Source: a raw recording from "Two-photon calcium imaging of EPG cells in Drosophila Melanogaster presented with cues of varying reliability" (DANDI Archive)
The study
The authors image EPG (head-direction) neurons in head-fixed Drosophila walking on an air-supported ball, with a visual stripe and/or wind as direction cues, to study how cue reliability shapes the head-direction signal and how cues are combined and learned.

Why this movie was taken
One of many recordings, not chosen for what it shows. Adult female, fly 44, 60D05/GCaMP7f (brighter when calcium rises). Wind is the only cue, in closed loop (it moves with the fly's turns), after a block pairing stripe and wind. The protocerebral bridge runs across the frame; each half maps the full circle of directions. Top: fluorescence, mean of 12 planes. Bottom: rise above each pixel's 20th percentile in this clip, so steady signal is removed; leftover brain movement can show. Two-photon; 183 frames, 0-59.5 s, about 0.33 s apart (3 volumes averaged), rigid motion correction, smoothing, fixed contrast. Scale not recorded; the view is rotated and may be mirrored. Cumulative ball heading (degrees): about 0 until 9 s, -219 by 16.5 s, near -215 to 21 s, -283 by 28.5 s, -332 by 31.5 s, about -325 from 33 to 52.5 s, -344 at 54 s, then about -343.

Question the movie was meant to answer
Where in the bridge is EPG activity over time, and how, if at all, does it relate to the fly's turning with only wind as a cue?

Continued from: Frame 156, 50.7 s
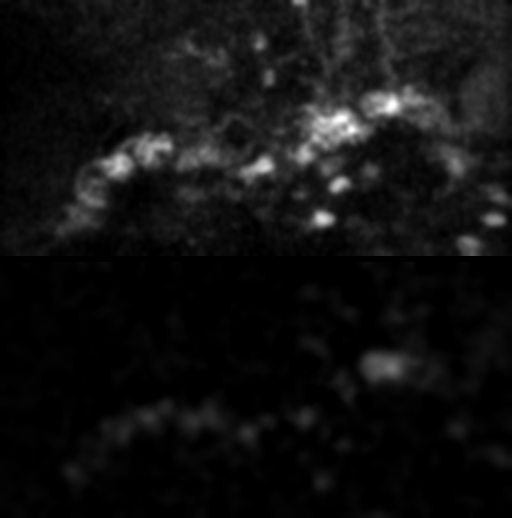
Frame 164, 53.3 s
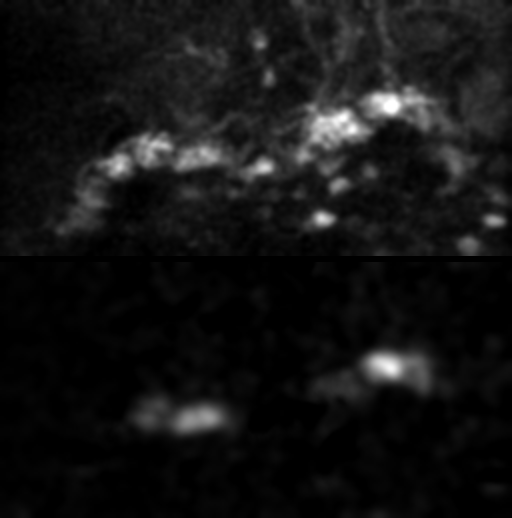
The EPG network rebuilds a strong, sharp heading bump in the place it had been holding weakly. GCaMP7f changes little until 51.7 s, edges up in both halves at 52.0–52.3 s, pauses, then climbs steeply from 53.0 s. The stronger copy brightens in its original glomerulus. The thinly spread partner condenses into its medial glomerulus and a weaker lateral neighbour, while activity at its lateral end disappears. Raw fluorescence rises at both peaks, so this is recovered calcium. Greater excitation with broad inhibition would produce this sharpening.

Ball heading is still about -325° at 52.5 s and reaches -344° by 54 s, so only the small first rise clearly precedes the turn; the steep climb may coincide with it. The midline spot and a nearby cell body dim abruptly at 53.0 s, as they did near the surges at 3.3 and 10.1 s. Such a brain shift would fit a fly starting to move, so increased walking or arousal drive is a likely cause, though walking is not recorded here. The weak state therefore kept its place, or wind restored it.

Shoulders appear on both sides of the stronger peak, the medial one only faintly at 53.3 s, so the bump is broadening at its base without a clear shift.

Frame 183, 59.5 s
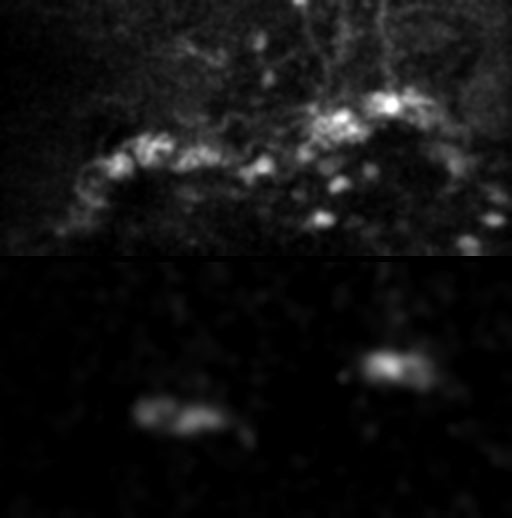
The EPG network broadens its heading bump toward one side, then trims it back to two neighbouring glomeruli in each half of the bridge. By 54.3 s GCaMP7f rises medial to the stronger peak and lateral to the other copy, a matched lean that fades through 55.2 s and is mostly gone by 56.2 s, while the main peaks stay put. The small turn to -344° is a continuation of the earlier turning, yet this lean runs opposite to the slide seen at 29.4 s. It is therefore probably spillover from strong drive, as at 3.3 s, rather than tracking.

Both copies dim through about 58.5 s and recover modestly by 59.5 s without moving. The last 19° turn is under half a glomerulus, too small to resolve here. With heading 17° short of a full rotation and the bump back in its starting zone, the endpoint fits tracking under wind alone. However, lags and unmatched leans remain, and internal turning signals cannot be separated from wind.

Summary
EPG neurons form a recurrent ring that holds one heading as two matched activity bumps, one in each half of the bridge. From other work, inhibition keeps one bump dominant, PEN neurons rotate it (PMC5440168) and sensory input anchors it.

Here a bump occupied medial glomeruli of one half and middle-to-lateral glomeruli of the other. It surged at 3.3 s, leaned briefly and returned, then dimmed while ball heading stayed near zero. During the first turn it strengthened and leaned slightly in the expected direction (10.1–11.1 s). A new zone then rose beside it (12.4 s) and replaced it by 13.7 s: the lateral end of one half and medial glomeruli of the other.

The network held that zone, with wobbles, until about 28 s. Activity returned to the starting zone at 29.4–31.7 s, as the fly neared a full rotation. The bump then sank almost to baseline by 43.2 s, began to recover in place at 52.0 s, climbed steeply from 53.0 s, and stayed there to the end.

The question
Partly. The movie shows clearly where activity is: the starting zone (0.0, 11.1 s), a second zone about three to four glomeruli away (20.6 s), then the starting zone again (33.3, 59.5 s).

Large changes in position accompany turning, and the endpoints fit heading: a -219° turn ends 141° from its start, and -332° to -344° is nearly a full rotation. The path between them does not follow the fly. The bump stayed within about one glomerulus of its start while the fly turned about 110° (to 12.4 s). It then moved the shorter way round, opposite to its usual direction for this turn sign in a stripe recording of the same fly. The bridge sites on the longer route stayed near baseline, although they shone strongly when the bump wrapped in that stripe recording. It then held still through the last 60° or so of that turn.

The second turn was followed in the expected direction, but late: the bump still sat near its old place at 28.1 s, when heading had reached about -283°. As far as the frames resolve, the bump went out and came back over the same arc while the fly nearly completed a circle. That argues against smooth integration of the first turn. Wind-based correction is a plausible cause, but with closed-loop wind always present one rotation cannot prove it. Matched leans also occurred without turning.

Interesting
1. Bump strength and position change separately. Activity surged at 3.3 s without a turn, and sank near baseline without lasting loss of its place before rebuilding at 53.0 s. A small brain shift came at or just before the surges at 3.3, 10.1 and 53.3 s, as a fly starting to move might cause. Walking or arousal may set the gain; a hidden trace or wind may keep the place. The observation is fairly secure, the cause is not. Test: align amplitude with forward speed, and remove wind during weak periods.

2. The two handovers differ. The first was a jump against the turn, with the old bump fading in about a second; the second ran with the turn, with old and new zones overlapping for over 2 s. One may be a sensory reset and the other PEN-driven. Confidence is fairly high for the route, low for the cause. Test: rotate wind independently of the fly, silence PEN neurons, and image single volumes or voltage.

3. Leans at 4.9 s and 39.2–40.5 s pointed toward the second zone without turning, and the jump at 13.1 s took the same direction. That zone may be a preferred state, perhaps shaped by training. Confidence is low. Test: compare leans before and after training, and in darkness without wind.

